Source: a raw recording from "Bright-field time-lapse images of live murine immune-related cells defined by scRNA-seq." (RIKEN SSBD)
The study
The depositors filmed single live mouse cells, then isolated each with an automated cell picker and profiled it by single-cell RNA sequencing, which gave its type. One set covers three cell lines (T cell, leukemia, hematopoietic progenitor); the other covers primary peripheral blood mononuclear cells (CD4+ T, CD8+ T and B cells).

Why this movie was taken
It is one of many recordings pairing a cell's appearance with its sequenced type, and was not chosen for any event. It shows one primary blood cell typed as CD4+ T. Imaging is greyscale bright field (Nikon Ti2-E, 20x objective), one focal plane, no reporter; brightness is optical contrast and depends on focus. There are 30 frames, 1 min apart, 0 to 29 min. The field is a 32 x 32 µm crop, enlarged 4x (bicubic) from 100 x 100 px to 0.08 µm per pixel, with fixed contrast and no frames dropped or averaged. The crop appears re-centred on the cell in each frame (inferred), so travel cannot be read and neighbours or debris may shift. No treatment, stimulus or control is recorded; medium, temperature and substrate are unknown.

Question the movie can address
What do this cell's outline, size, internal texture and contrast look like over 29 min, and do they change?

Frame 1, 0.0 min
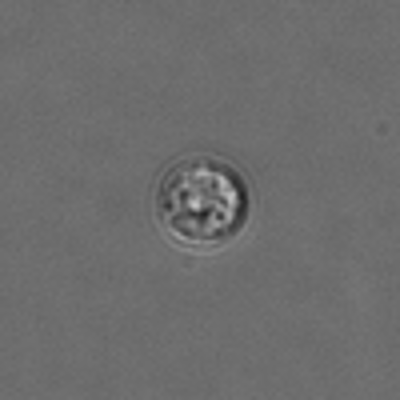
This primary mouse CD4+ T cell, typed by sequencing after filming, is a helper lymphocyte. In blood such cells are mostly quiescent: a large nucleus of largely condensed chromatin nearly fills the cell, and a thin cytoplasmic shell holds a few mitochondria and vesicles. A cortex of actin and myosin beneath a membrane bearing short microvilli keeps the cell round in suspension. Chemokine and integrin signals normally make it polarise and crawl, with a leading edge and a trailing uropod, while antigen recognition through the T-cell receptor makes it spread and, over many hours, enlarge. No such stimulus is recorded here, so the movie tests whether shape, size and interior stay stable over half an hour.

At the start the cell is round and unpolarised, about 7 µm across, as expected for a small resting lymphocyte. It shows no lamellipodium, uropod or bleb, so its cortex is probably under even tension. The coarse interior mottling probably combines clumped chromatin with organelles in the thin cytoplasm, but without a stain the nuclear boundary cannot be traced, and focus affects each spot's contrast. The smooth, continuous edge suggests an intact membrane, although one frame cannot establish viability or activation state.

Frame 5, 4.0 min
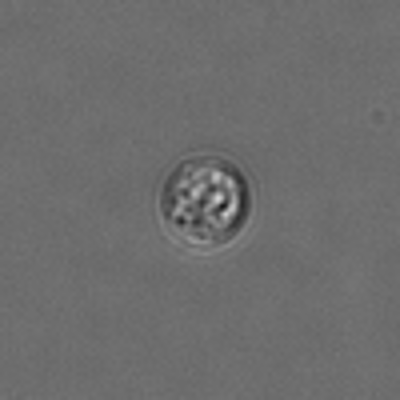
The T cell holds its round form while it, or its contents, probably turns in place. Its diameter stays near 7 µm and no protrusion, uropod or bleb appears, so cortical tension probably remains balanced and nothing suggests polarisation or spreading.

Between 0 and 1 min the whole interior matches itself after a counterclockwise turn of about 20°: a bright spot 0.8-0.9 µm from the centre and the spots nearer the membrane all shift by a similar angle. Between 2 and 3 min a clockwise turn of about 50° fits, less securely. Mitochondria or vesicles hauled separately by motors would not keep step like this, so turning of a loosely held cell or of its nucleus is the better reading. From 1 to 2 and 3 to 4 min no angle gives a secure match, so tilting, focus changes or local organelle motion probably added to the turning. A bright spot lies near the centre at 0, 1, 2 and 3 min and is smaller and more off-centre at 4 min; it may be one refractile organelle or nuclear structure, but its identity across the unmatched minutes is unproven. The darker crescent along one edge stays put while the interior turns, so it is more likely optical than a cytoplasmic structure.

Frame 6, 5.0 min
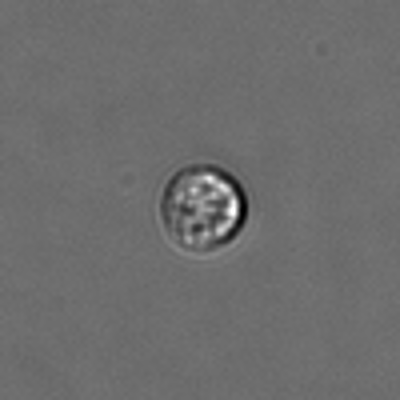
The T cell probably keeps its resting, rounded state through this minute: its outline remains smooth and about 7 µm across, with no bleb, ruffle or uropod to suggest that the actomyosin cortex has broken symmetry. Its border has become much darker, most strongly on the side that already carried the crescent, with a brighter band just inside. Such a rise all along that arc within a minute fits a focus change better than material gathering at the cortex, perhaps because the loosely held cell bobbed or the stage drifted. The slightly smaller apparent diameter can be explained the same way, so it is not evidence of water loss or contraction.

The interior spots are again in a new arrangement, with fewer, broader dark patches. Organelle movement or cell rotation may contribute, but the focal plane probably now cuts the nucleus and cytoplasm at another level, so this interval cannot separate them.

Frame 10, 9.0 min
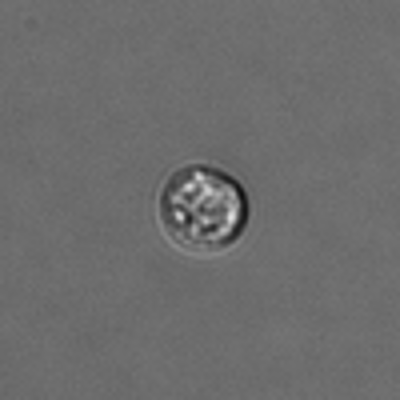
The T cell remains round and about 7 µm across, with no lasting protrusion, bleb or uropod, so its cortex still appears to resist polarisation. One shoulder of its outline, on the dark-crescent side, looks slightly flattened at 9 min. That could be a small local cortical deformation or a different view of a turning cell, but it is too slight to count as a shape change. The strong dark border has faded again around much of the cell, most clearly opposite the crescent. This supports the earlier focus explanation and argues against lasting build-up of material at the cortex.

The interior keeps reorganising each minute and now shows a compact bright spot beside a dark one near the edge opposite the crescent. Similar bright spots lay nearer the centre at 7 and 8 min, but their dark neighbours differ, so they cannot be confirmed as one organelle moving outward. Organelle motion, cell turning and residual focus changes all remain possible.

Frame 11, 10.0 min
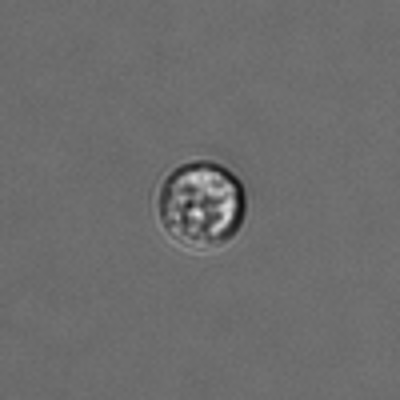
The T cell still keeps a rounded, unpolarised form about 7 µm across, and no bleb, uropod or spreading edge appears. The slight flattening on the dark-crescent side persists for a second minute and now meets the neighbouring edge at a faint corner. Persistence makes a real, shallow cortical irregularity somewhat more plausible, perhaps from locally uneven actomyosin tension or something pressing from within, but the cell is not extending there, so this is not polarisation.

The dark border has returned around more of the cell, with a broad bright band inside the crescent side. This second rise and fall suggests that the cell's height relative to focus fluctuates, rather than its cortex thickening. A bright spot and a dark spot again lie side by side, now nearer the centre and in a different orientation. They could be one organelle carried inward or around by cell turning, but the rest of the interior has also changed, so their identity remains unproven.

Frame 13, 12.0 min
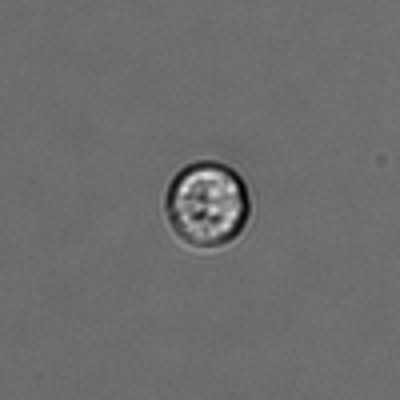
The T cell remains round and unpolarised, near 7 µm across, but its cortex still seems slightly uneven. The flattened shoulder seen at 10 min has become more rounded, while a faint corner lies farther along the same side at 11 and 12 min. One shallow irregularity carried around by cell turning could explain this, as could one patch of cortex relaxing while another bends. Neither grows into a bleb or protrusion, so there is no sign of a developing leading edge.

The dark border faded at 11 min and is now strong around most of the cell, including much of the side opposite the crescent. That reversal again fits changing height or focus better than cortical thickening.

Inside, the bright–dark pair cannot be followed through the streakier texture at 11 min, and two dark patches now lie side by side off-centre. They may be organelles or chromatin clumps newly brought into view, so continuous inward transport of one organelle has no support.

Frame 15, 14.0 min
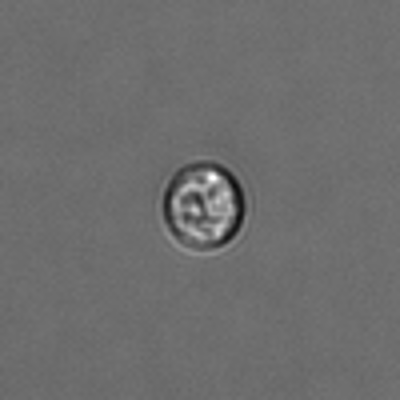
The T cell stays unpolarised but becomes slightly oval, from nearly round at 12 min to about 6.5 by 7.3 µm at 14 min. The outline lengthens a little at each step, and the faint cortical corner smooths away by 14 min. A mild redistribution of actomyosin tension could do this, as could a slightly non-spherical cell turning to show a longer profile. The difference is only about two original camera pixels, and both ends remain rounded without a lamellipodium or uropod, so this is not evidence of polarisation.

Inside, the paired dark patches give way to a curved dark band around a bright spot, while a compact bright spot appears near the membrane on the crescent side. These may be chromatin clumps and a refractile vesicle or other organelle brought into view by turning. The border contrast also changes again, so a focus shift could contribute, and neither bright spot can be traced securely to an earlier structure.

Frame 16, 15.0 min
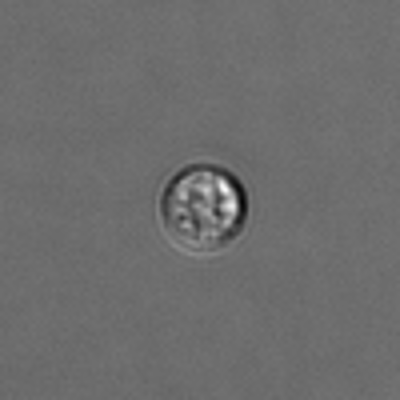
The T cell returns to a nearly round profile about 7.1 µm across, so the slight elongation did not develop into polarisation. Its short axis widens from about 6.5 µm while its long axis barely changes. A slightly flattened cell turning to show a broader face could produce this, as could a brief cortical deformation relaxing, with focus contributing. The widening alone is not evidence of swelling, and the cell still has no uropod, bleb or lamellipodium. The border has faded opposite the crescent but stays strong on the crescent side, so the focal level or tilt probably changed as well.

The curved dark band around a bright spot is gone. An elongated bright spot now lies about 1 µm along the crescent-side membrane from the compact one seen at 14 min. It could be the same refractile organelle carried by cell turning, but a second bright patch beside it, where a bright band has come and gone with focus before, makes that identity uncertain.

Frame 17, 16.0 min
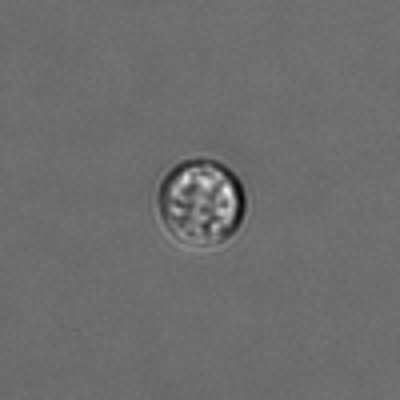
The T cell may have turned by roughly 20-25° in the plane of view while keeping its shape. Two bright patches beneath the crescent-side membrane each shift about 1 µm clockwise along it, and a bright-dark group near the opposite membrane shifts by a similar angle in the same sense. Coordinated movement on both sides suits a loosely held cell, or its interior, rotating better than separate organelles being hauled by motors. The match is incomplete, because several central dark spots do not follow the turn. Tilting, local organelle motion or chance resemblance could contribute.

The border is nearly unchanged, strong on the crescent side and weak on part of the opposite side, so a large focus shift is a less likely cause of this rearrangement. The crescent stays put as the patches move, supporting its optical origin. The outline remains round, about 7 µm across, without a bleb, uropod or leading edge, so turning would not imply polarisation.

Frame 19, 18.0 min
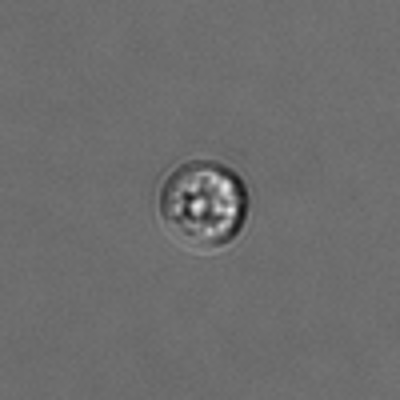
The T cell probably keeps turning clockwise in the plane of view at first, then also tilts, while its outline stays round. From 16 to 17 min the whole interior matches after a turn of only about 7°, centre and rim alike, so the earlier turn continues more slowly. Shared movement on all sides strengthens the case for the whole cell or its contents rotating, rather than separate organelles being transported.

From 17 to 18 min the crescent-side patches fit a further turn of roughly 25°, but the rest of the interior does not match securely at that or any other angle, so the size of this turn is unknown. A bright spot about 1 µm wide, ringed by dark patches, now dominates near the centre. It may be a refractile organelle or nuclear structure tilted or focused into view; the border fades away from the crescent over the same minute, so its appearance need not mean that anything formed.

The cell remains about 7 µm across without a bleb, uropod or leading edge, as expected for passive turning of an unpolarised cell, though passivity itself is a guess.

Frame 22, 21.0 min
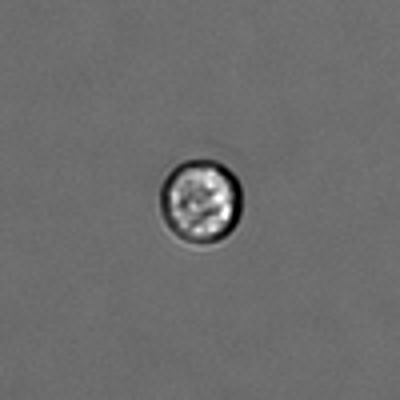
The T cell probably turns clockwise to 19 min, swings back further than it came by 20 min, then nearly stops. Between 18 and 19 min the whole interior matches after a clockwise turn of about 20°. From 19 to 20 min it matches best after a counterclockwise turn of about 50°, which carries the near-central bright spot around the cell centre with its neighbours; comparing 18 directly with 20 min gives the expected net backward turn of about 30°. From 20 to 21 min the peripheral spots and an oblique dark bar shift by only about 5°. Reversal with centre and rim in step suits a loosely held cell, or its nucleus, jostled to and fro better than organelle transport or a motor turning it steadily one way.

The central spot shrinks and dims by 20 min, so a refractile organelle or nuclear structure may have tilted or drifted out of focus. The border then darkens all around at 21 min, making focus the likelier reason for the brighter interior and apparent narrowing to about 6.8 µm, rather than chromatin change or shrinkage. No bleb, uropod or leading edge appears.

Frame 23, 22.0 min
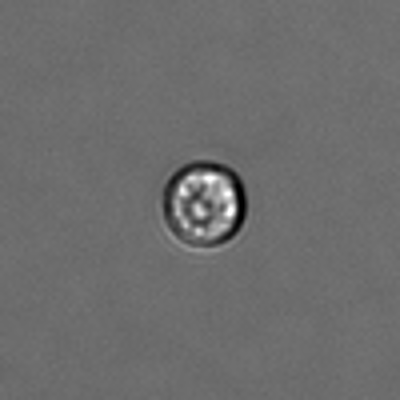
The T cell probably tilted or bobbed slightly, bringing a different level of its nucleus and cytoplasm into view, while its resting form hardly changed. A bright spot ringed by dark patches again stands out near the centre, where only a small, weaker spot lay at 21 min, and the oblique dark bar is lost. The interior as a whole matches that of 18 and 19 min once turned back by about 40° and 55°, so this is probably the same refractile organelle or nuclear structure in the same surroundings, returned to focus. The border also weakens on part of the side opposite the crescent, which favours a change in height or tilt over chromatin remodelling.

The clockwise turn does not resume: two bright patches beneath the crescent-side membrane and one near the adjoining edge fit a shift of about 10-15° the other way, but features elsewhere do not clearly follow. A small backward rock is possible, as expected for a loosely held cell. The crescent side is slightly flattened and meets the adjoining edge at a blunt corner, by less than 0.1 µm, so this is at most a shallow cortical unevenness. The cell stays about 6.9 µm across, without a bleb, uropod or leading edge.

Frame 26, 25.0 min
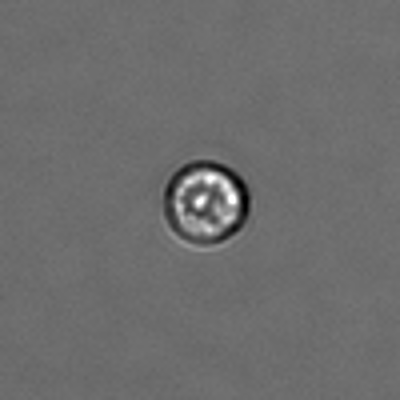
The T cell, or its contents, resumes a clear clockwise turn: about 44° from 22 to 23 min, then about 13° and 8° in the next two minutes, roughly 65° in all. Nearly every bright patch beneath the membrane and the near-central bright spot shift together, by the same angle at centre and rim, so the interior turns as one piece rather than being rearranged by motors. The outline stays rounded and unpolarised.

A bright spot near the centre can be picked out every minute, dimming at 24 min and becoming bright and elongated at 25 min. It keeps its place among its neighbours as they turn, so one refractile organelle or nuclear structure is likely, although light focused by the round cell could contribute. At 24 min the border darkens all around, the spot weakens and an oblique dark bar lies beside it. The bar matches that of 21 min turned clockwise by about 50°, so it is probably the same structure carried round and brought back into focus as the cell bobs or tilts slightly, rather than chromatin remodelling.

The crescent-side edge forms a blunt corner at 23 min, near where a 44° turn would carry the corner of 22 min, which hints that the cell surface turns too. The corner softens at 24 min and is angular again at 25 min; it is only about 0.1 µm high. The width is about 6.8 µm, and no bleb, uropod or leading edge develops.

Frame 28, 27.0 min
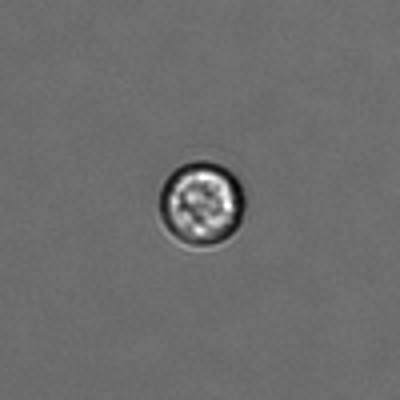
The T cell probably rocks in the plane of view instead of turning steadily. From 25 to 26 min the interior swings about 13° counterclockwise, and by 27 min it has swung back clockwise by about 26°. Bright patches around the whole rim and the off-centre bright spot follow in the same sense both times, and the 26 min interior is almost that of 24 min again. Reversal in step on all sides suits a loosely held cell jostled by thermal or fluid motion, or held by a flexible contact, better than independent organelle transport.

The off-centre spot dims and becomes broad and diffuse at 27 min while the border stays dark all around, so the cell probably also tilts or bobs, shifting a refractile organelle or nuclear structure out of focus. The angular edge seen at 25 min rounds off, arguing against a growing cortical deformation. The cell stays about 7 µm across with no bleb, uropod or leading edge.

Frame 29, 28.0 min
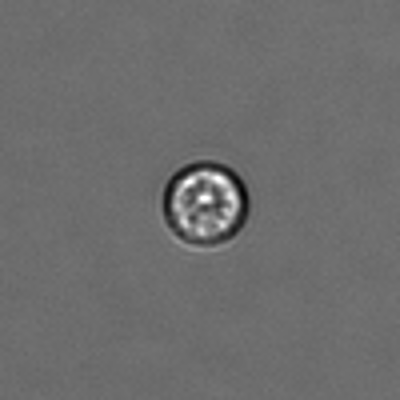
The T cell, or its contents, probably swings on clockwise by a further 45-50°, while its resting form is unchanged. The match from 27 to 28 min is weaker than for earlier turns, so some tilt or roll probably came with it, but the 28 min interior also matches that of 25 and 26 min turned by about 60° and 70°, as such a swing requires. The diffuse off-centre spot at 27 min gives way to a compact, very bright spot about 0.7 µm away, closer to the centre and flanked by dark patches. Turning the 25 min interior carries its elongated bright spot onto this one, so it is probably the same refractile organelle or nuclear structure, moved round by the swing and sharpened by a slight tilt or focus change. The border lightens only modestly, and light focused by the round cell could add to the spot.

The outline stays smooth and about 7 µm across, with no bleb, uropod or leading edge, so the changed interior is not evidence of activation or chromatin remodelling.

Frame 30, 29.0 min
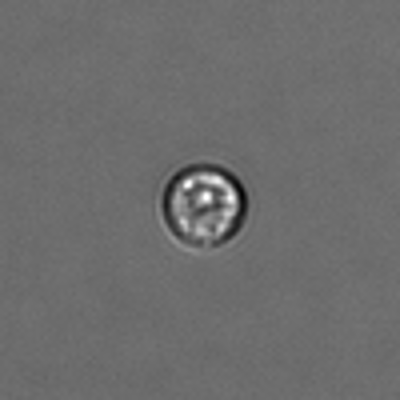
The T cell ends the recording still rounded and unpolarised, with almost no in-plane turning in the last minute. The interior matches the previous minute without rotation: bright patches beneath the crescent-side membrane nearly hold their places, and the near-central spot persists within about 0.3 µm, changing from elongated to rounder. This strengthens the case for one refractile organelle or nuclear structure, though focusing by the cell could contribute. An oblique dark bar now lies beside this spot, and the border lightens, so slight tilting or a focus change probably accompanies the pause.

A gap 0.5-0.7 µm wide, about two original camera pixels, interrupts the dark border on its weaker side. It appears without any turn of the interior, so it was not simply carried in from another side. A small vesicle, surface fold or microvilli could locally cancel the edge contrast. Nothing bulges or escapes there and the width stays near 7 µm, so rupture has no support, but one frame cannot identify it. Across 29 min, the cell's border contrast fluctuates and its interior turns, while its size and shape show no sustained change or visible sign of activation.

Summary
A resting CD4+ T cell keeps a round body through cortical actomyosin tension around a nucleus that nearly fills it; this is known from other work. Here the cell stayed rounded and about 7 µm across from 0 to 29 min, with no lasting protrusion, bleb or uropod, so it showed no sign of polarising, spreading or enlarging. Another CD4+ T cell of this dataset, filmed the same way, pushed out and withdrew blunt tails within minutes, so such events would have been visible. Slight corners (10–12, 22–25 min) and a small elongation at 14 min all relaxed, which suggests minor cortical unevenness or a changing view of a slightly non-spherical cell.

Much of the interior's apparent rearrangement is turning of one pattern. The cell or its contents turned about 20° counterclockwise from 0 to 1 min and probably about 50° clockwise from 2 to 3 min; most other minutes before 15 min have no secure match, probably because of tilting and focus changes. Clear clockwise turning followed from 15 to 17 min. From 18 min the same pattern can be followed to the end: clockwise about 20° to 19 min, back about 50° by 20 min, little change to 22 min, clockwise about 65° to 25 min, back 13°, then clockwise about 70° from 26 to 28 min, and a final pause. At 29 min a small gap interrupted the border without bulging or leakage.

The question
The movie answers this partly. Outline and size are answered clearly: the cell is round and close to 7 µm throughout, and its variation (about 6.5–7.3 µm) is within a few original pixels. The interior is coarse and mottled at 0 min. It changes nearly every minute in appearance, but from 18 to 29 min the arrangement itself largely persists and turns, which argues against wholesale organelle or chromatin rearrangement then. Contrast does change: the border is a one-sided crescent at 0 min and dark almost all around from 21 min, and the interior brightens in step with it. One unstained focal plane cannot separate cell turning from nuclear turning, nor exclude small organelle movements. Activation state and thickness remain unknown.

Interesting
1. The cell, or its interior, turns to and fro by up to about 50° a minute, with centre and rim in step. A free sphere of this size in water would turn by roughly 35–45° a minute through thermal motion alone (my estimate), so no motor is needed, and the reversals fit this. That the pattern stays recognisable after 18 min suggests tilting had become limited, perhaps because the cell rested on or was weakly tethered to the substrate by microvilli; cytoskeletal turning of the nucleus is an alternative. I am confident of turning, but not of its cause. Faster imaging with separate membrane and nuclear dyes, with fixed cells as a control, would test this.

2. A bright spot near the centre keeps its place within the turning pattern from 18 to 29 min, although it is weak at 20–21 and 27 min. It could be a refractile organelle or a nuclear structure; light focused by the cell may add to it but would not by itself turn with the neighbours. Confidence in one persistent object is moderate. A near-central spot at 0–3 min cannot be linked to it. Focal stacks with DNA, mitochondrial and lipid dyes would identify it.

3. The border strengthens about twofold between the first and last minutes while the apparent width falls slightly, from about 7.0 µm up to 20 min to 6.8 µm from 21 min. The width drops in the same minute as the border darkens and does not fall further, so a focus change is likeliest; mild water loss that raises the refractive index is a weaker possibility. Quantitative phase imaging with focus lock, beads and osmolarity controls would distinguish them.

